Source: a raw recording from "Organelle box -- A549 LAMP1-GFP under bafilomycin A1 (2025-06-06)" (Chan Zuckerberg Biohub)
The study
Live, uninfected A549 human lung adenocarcinoma cells, endogenously GFP-tagged at LAMP1 (a lysosome marker), were given bafilomycin A1 (5 or 50 nM), which blocks lysosomal acidification, or the vehicle DMSO, 3 h or 20 h before the first frame. Nine fields were filmed per condition; fields of one well may overlap and are not independent replicates.

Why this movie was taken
It is one DMSO (vehicle control) field from well 04, treated 3 h before the first frame. It was not chosen for what it shows and may be uneventful. Top left: LAMP1-GFP. Top right: brightfield, one plane. Bottom left: nuclear stain. Bottom right: merge, GFP green and nuclear stain magenta. Spinning-disk confocal, 0.349 µm per pixel. There are only 4 frames, at 3, 4.65, 5.65 and 6.65 h after treatment, so cells can move, divide or detach unseen between them. GFP is a maximum projection that may not span the cells' whole depth. Fluorescence is reduced in size, with gamma 0.7 and fixed contrast; the brightest parts can saturate. Bleaching, drift and focus are uncorrected.

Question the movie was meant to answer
In vehicle-treated cells, how do the LAMP1-GFP signal, the nuclei and the cells look, and does anything change over these hours?

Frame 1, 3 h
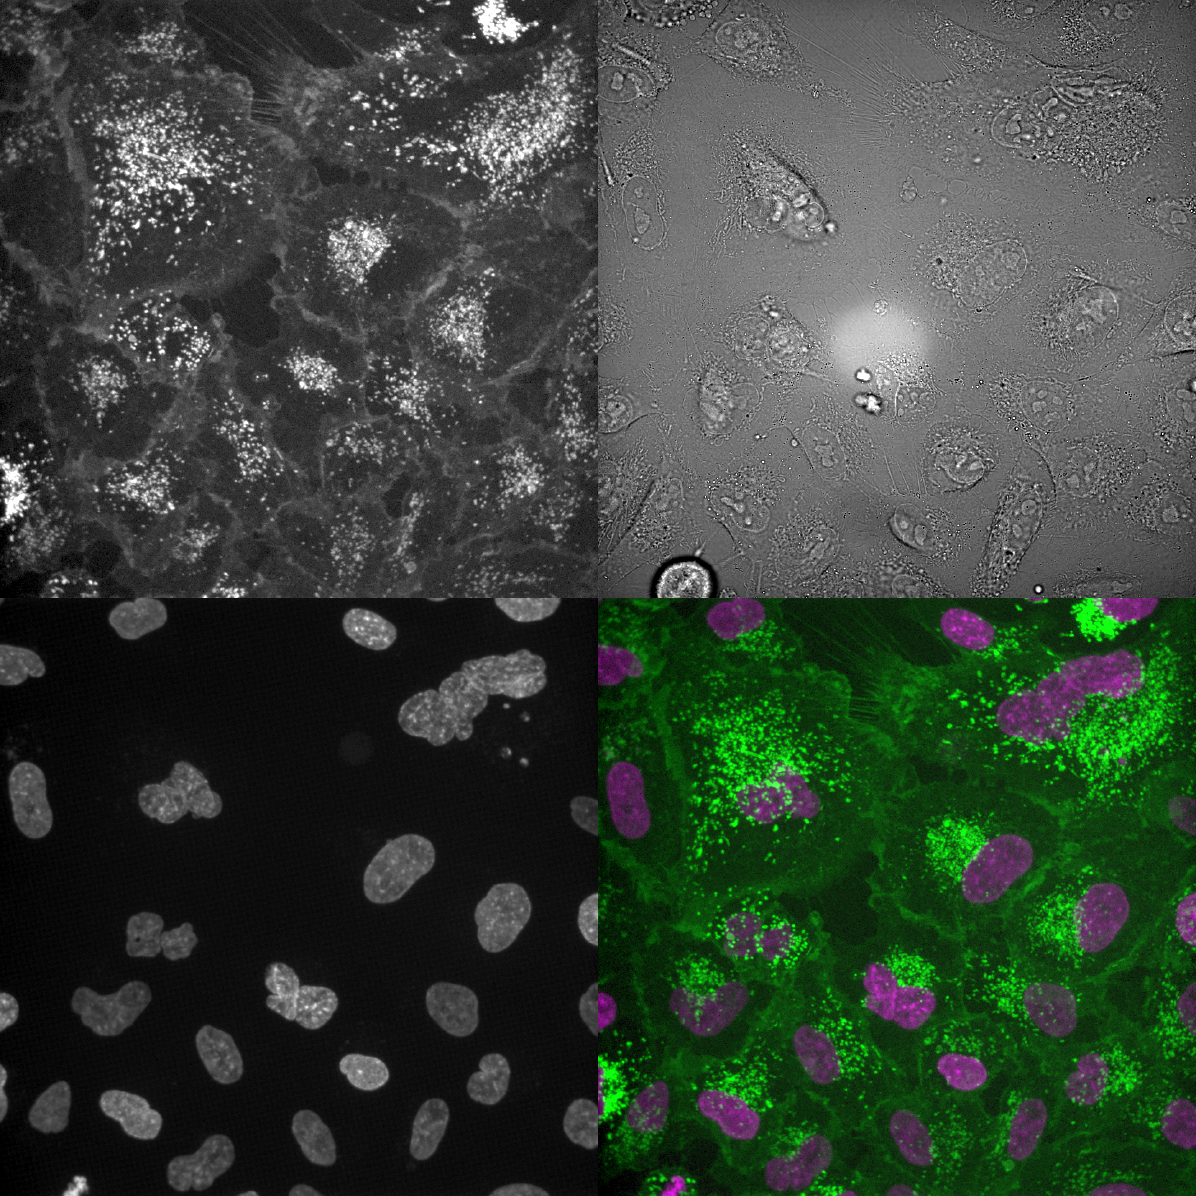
These A549 cells are a flat epithelial layer whose lysosomes carry GFP on LAMP1, an abundant glycoprotein of the lysosomal membrane. Normally the V-ATPase pumps protons into lysosomes so their hydrolases can digest endocytic and autophagic cargo, while dynein and kinesins set their position along microtubules. Bafilomycin blocks that pump; this DMSO well keeps it available and shows the baseline. LAMP1-GFP reports the amount and location of lysosomal membrane, not its pH.

At 3 h the lysosomes are numerous, mostly discrete puncta. In many cells they gather to one side of the nucleus, probably around the centrosome, with others scattered outward. Weaker GFP along cell margins and thin fibres fits a small LAMP1 pool at the plasma membrane, through which some LAMP1 is known to traffic.

Most cells are spread, with smooth, oval interphase nuclei, but several have lobed or clustered nuclei. The two largest such cells also hold very extensive lysosome populations, suggesting that lysosome content scales with cell size. They are probably polyploid after failed divisions, and small DNA-stained bodies near one may be micronuclei or debris. One rounded cell at the lower edge has compact, bright chromatin, so it is either mitotic or dying; one frame cannot decide.

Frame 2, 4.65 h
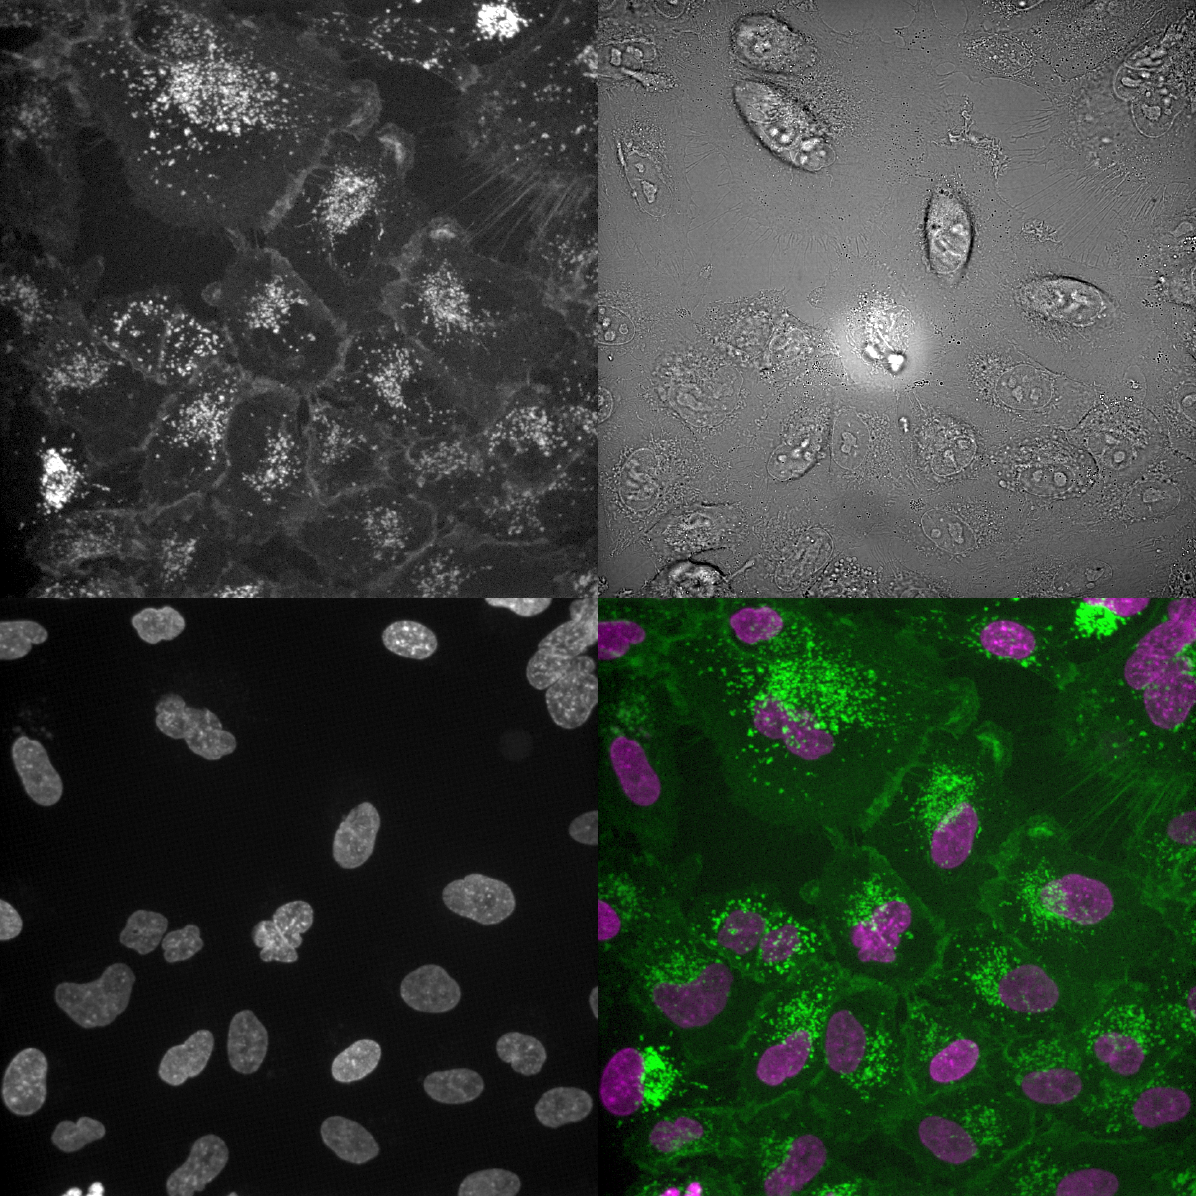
The cells are migrating individually within the layer, and their lysosomes travel with them. Nuclei have moved a median of about 10 µm in 1.65 h, in differing directions, so this is not stage drift. The huge multilobed cell has moved toward the field edge, with long parallel fibres on the side it left, probably retraction fibres still anchored to the substrate. Two mid-field cells now carry bright membrane folds, probably actin-driven ruffles, at margins on the same side as their lysosome clusters. Their nuclei, if matched correctly, have moved roughly 18 and 10 µm toward the side where their lysosomes lay at 3 h. That fits a polarised cell with its centrosome and lysosomes ahead of the nucleus, though the gap hides the route.

In the other giant cell, the nucleus has moved about 24 µm and the lysosome field has kept pace, staying about 12 µm from the nuclear centre. The field is now a longer, flatter cluster on one side of the nucleus, but its overall spread is little changed, so altered cell shape explains it without a net shift toward dynein-driven inward transport. Elsewhere lysosomes remain discrete puncta, without general swelling; they are about a quarter dimmer, as bleaching could explain.

At the lower edge, the formerly rounded cell has flattened, while its DNA appears as compact, bright bodies. Rounding followed by re-spreading suggests that it was in mitosis and has left it, perhaps abnormally. Apoptotic fragmentation remains possible because the field edge cuts it off.

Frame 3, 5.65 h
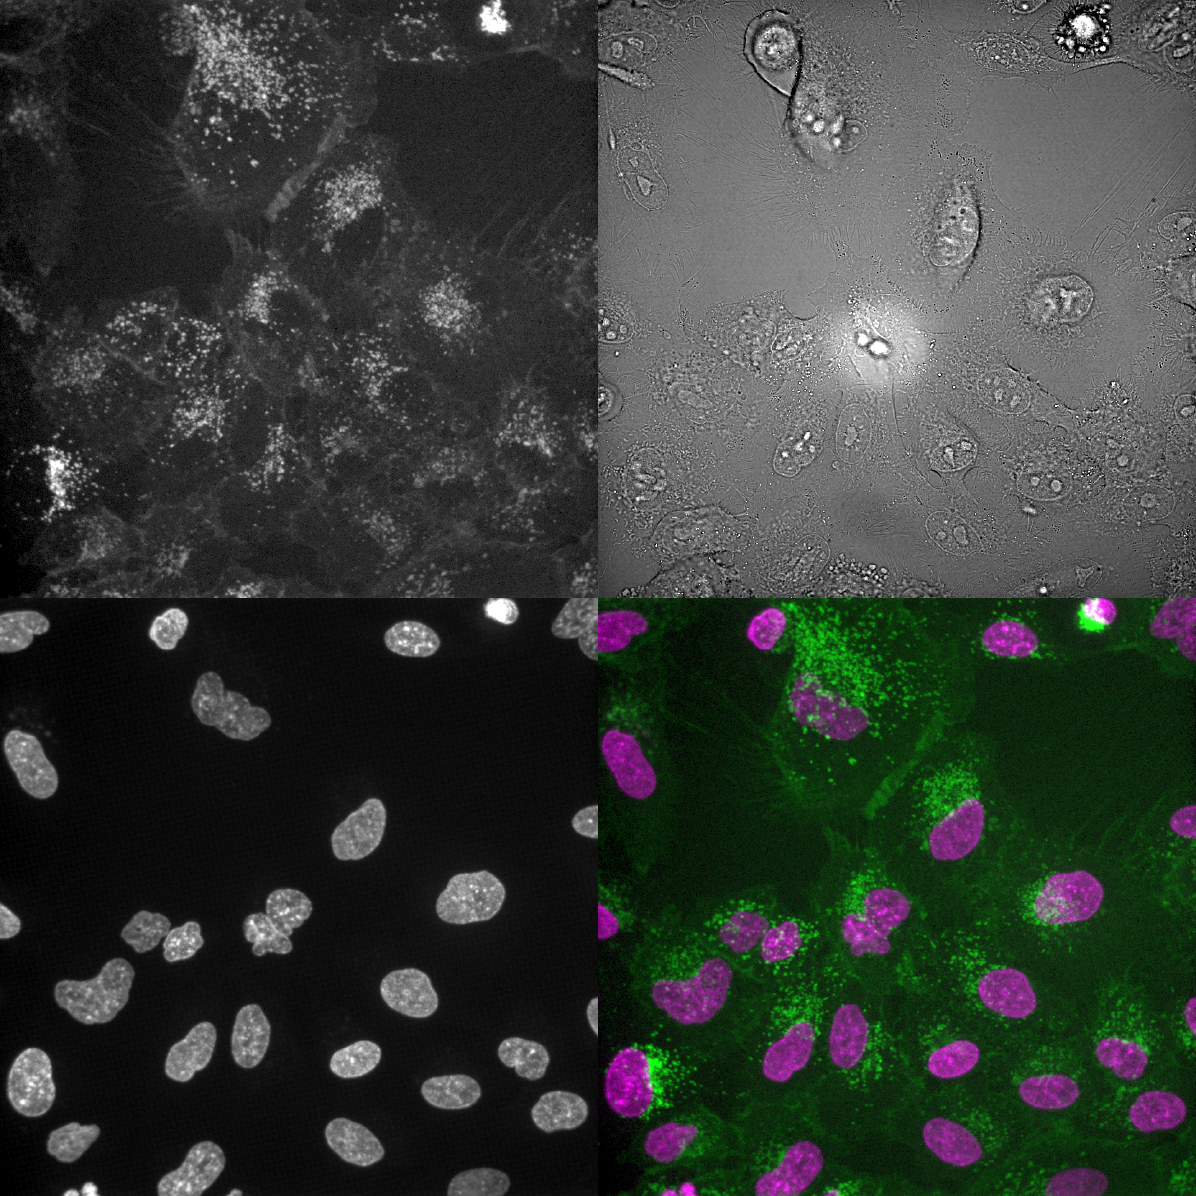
Migration has slowed sharply across the layer: nuclei have moved a median of only about 2 µm in this hour, against roughly 6 µm per hour before. Most nuclei have also become about 60% brighter without shrinking, so dye accumulation is likelier than chromatin compaction. The two changes coincide, but nothing here shows that one causes the other.

A cell at the top edge has probably entered apoptosis. Its nucleus was broad and smooth an hour ago but is now small and intensely stained, and in brightfield the body is rounded and covered in blebs or vesicles. Caspase activity would explain both. Its bright LAMP1-GFP mass persists but covers about half its former area, as the cell shrinks around it; GFP cannot show whether the membranes are intact. One death does not implicate the vehicle. The cell beside the upper-left giant is also rounding up, with a somewhat smaller nucleus, but it keeps a smooth outline.

The giant cell has pulled in its left margin by about 25 µm, leaving fine, probable retraction fibres across the widened gap. Its nucleus moved about 14 µm in the same direction while the opposite margin held, so its rear is retracting behind a stationary front. Its lysosomes form an elongated field still about 13 µm from the nuclear centre. The two mid-field ruffles have gone, as expected of short-lived actin protrusions.

Elsewhere lysosomes remain punctate and clustered beside nuclei. GFP is dimmer again, which bleaching or focus could explain, so LAMP1 loss cannot be inferred.

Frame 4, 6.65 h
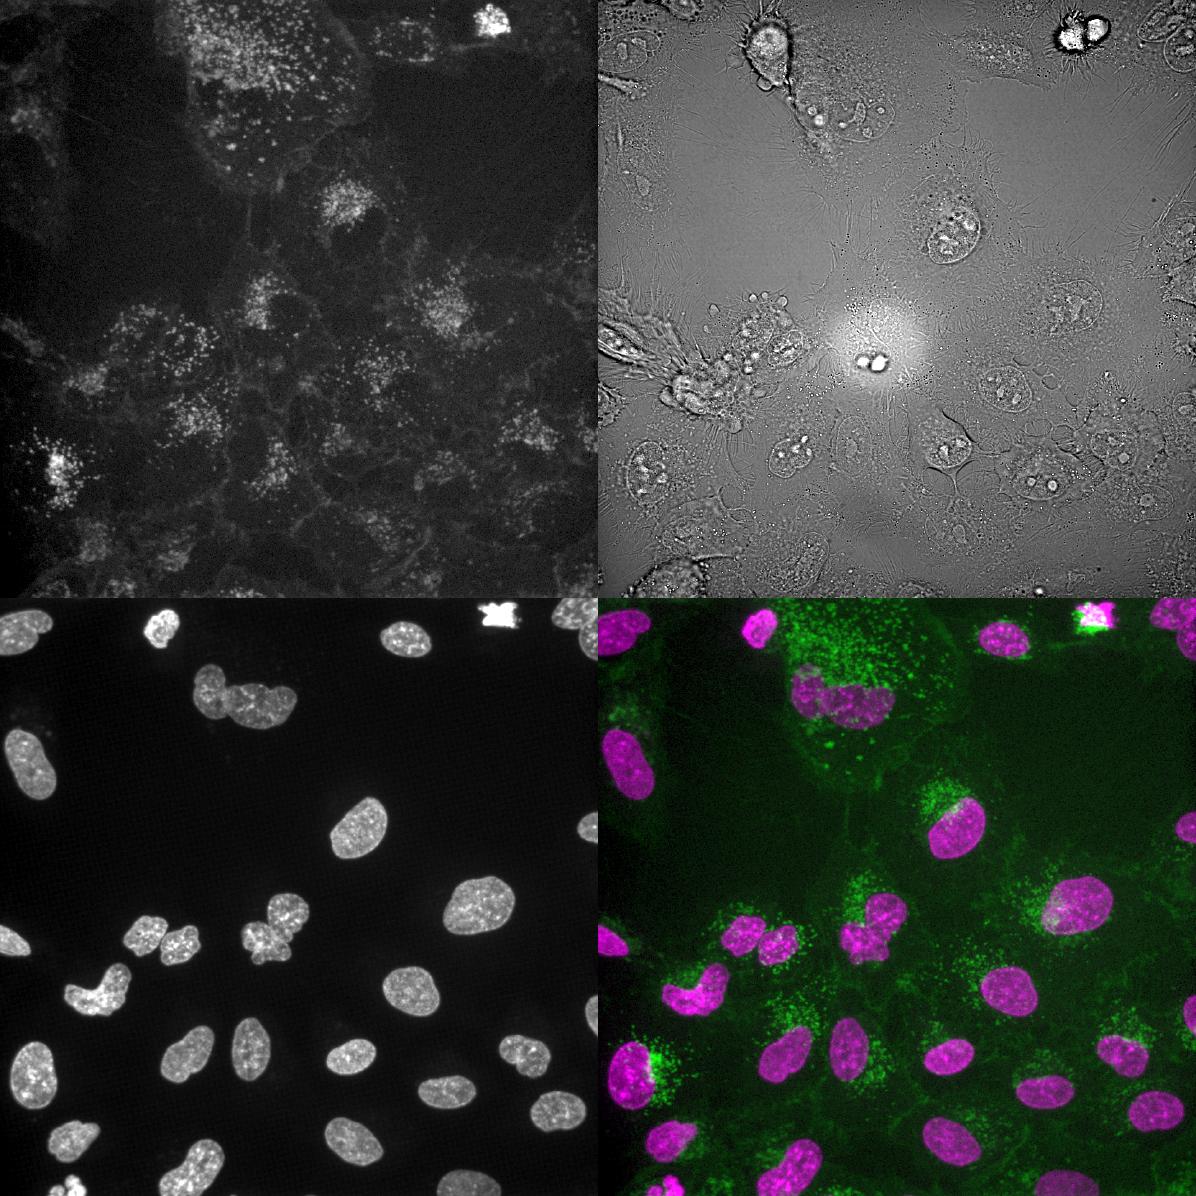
Several cells are contracting while most of the layer stays quiet, with nuclei moving a median of only about 1.4 µm in the hour. On the left, the cell with the bent nucleus has drawn in to a rough body with blebs and fine peripheral spikes, probably actomyosin contraction leaving retraction fibres. Its nucleus has lost nearly 30% of its area and is now a narrow, brighter V, and its lysosomes remain punctate but more tightly grouped. The cell at the left edge has also pulled in, and the neighbouring cell with paired nuclei now has round blebs or vesicles along its margin. The cell beside the upper giant, already rounded an hour ago, has gained a fringe of spikes and a few blebs; its nucleus has brightened about as much as the layer as a whole. These may be early death or reversible contraction; imaging stress is possible, and vehicle cannot be blamed.

The top-edge cell has gone further: its body is now two refractile lobes, each only about 10 µm across, and its chromatin is jagged and very bright. The shrinkage favours continued apoptosis, though jagged chromatin alone could suggest mitosis. The lower-edge cell stays flatter than at 3 h with its DNA in compact, separate bodies. Lasting re-spreading fits an abnormal exit from mitosis at least as well as apoptotic fragmentation.

The giant cell's retraction has nearly stopped: its left margin holds and only its lower edge draws back a little, while its nuclear lobes spread apart. Elsewhere lysosomes stay discrete and juxtanuclear, without general swelling.

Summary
Lysosomes digest endocytic and autophagic cargo using acid that the V-ATPase makes, and motors position them along microtubules. LAMP1-GFP marks their membrane and does not report acidity. At 3 h, most A549 cells were spread, with punctate lysosomes often clustered beside smooth interphase nuclei and a faint LAMP1 pool at their margins. By 4.65 h, nuclei had moved a median of about 10 µm with their lysosomes, one huge multilobed cell had reached the field edge, and two others bore probable actin ruffles that were gone by 5.65 h. Movement then fell to about 2 µm in the next hour and 1.4 µm in the last. The upper giant cell's lysosomes changed shape as a group but stayed about 12 to 13 µm from its nuclear centre while the cell moved and, by 5.65 h, retracted its rear. A top-edge cell showed condensed chromatin and a rounded, blebbed body at 5.65 h and had become two small refractile lobes by 6.65 h, so it was probably apoptotic. The cell beside the giant rounded at 5.65 h; at 6.65 h the cell with the bent nucleus and some of its neighbours contracted. Most other cells stayed spread. Visible GFP fell while the nuclear stain brightened.

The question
Partly answered. In all four frames, vehicle-treated cells kept discrete, mostly juxtanuclear lysosomes of steady apparent size, and most nuclei stayed smooth and in interphase. What changed was cell behaviour: migration (3 to 4.65 h), then slowing, rear retraction and one probable death (by 5.65 h), and wider contraction (6.65 h). No division can be followed. GFP punctum contrast fell in every interval, by about a quarter at 4.65 h and by more than half at 6.65 h. Similar falls, a slowing and a nuclear-stain rise occur in three other fields of this well, in one DMSO field treated 20 h earlier and in one bafilomycin field. They are therefore not specific to vehicle or its duration and probably come from imaging or staining; bleaching is the simplest reason for the GFP fall, though LAMP1 amount stays unresolved. Without untreated cells, a DMSO effect cannot be excluded, and acidity was not measured.

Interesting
First, two cells carried exceptionally bright, compact LAMP1 masses from the start. The top-edge one condensed its chromatin by 5.65 h; the left-edge one kept an intact nucleus and its mass loosened. Lysosome overload might precede death in some cells, but two cells make this weak. Tracking many cells with a galectin-3 damage reporter and a caspase dye would test it.

Second, the lower-edge cell was round at 3 h, then flattened while its DNA stayed in separate bodies. Re-spreading after a failed mitosis fits at least as well as apoptosis. In other cells, mitotic slippage left deformed, lobed nuclei whereas cytokinesis failure did not (PMC13672370), so slippage could also have made the multilobed giants here. Confidence is low because the edge cuts the cell off; five-minute imaging with H2B, a lamin marker and a caspase dye would decide.

Third, migration stalled in the hour when most nuclei became about 60% brighter, before the wider contraction. Dye accumulation with light or dye damage could link them, but this is only a correlation. One live DNA stain, SiR-Hoechst, can damage DNA even without illumination (PMC5962532); whether this movie's stain does is unknown. Unstained and unilluminated wells, scored for motility, γH2AX and contraction, would test it.

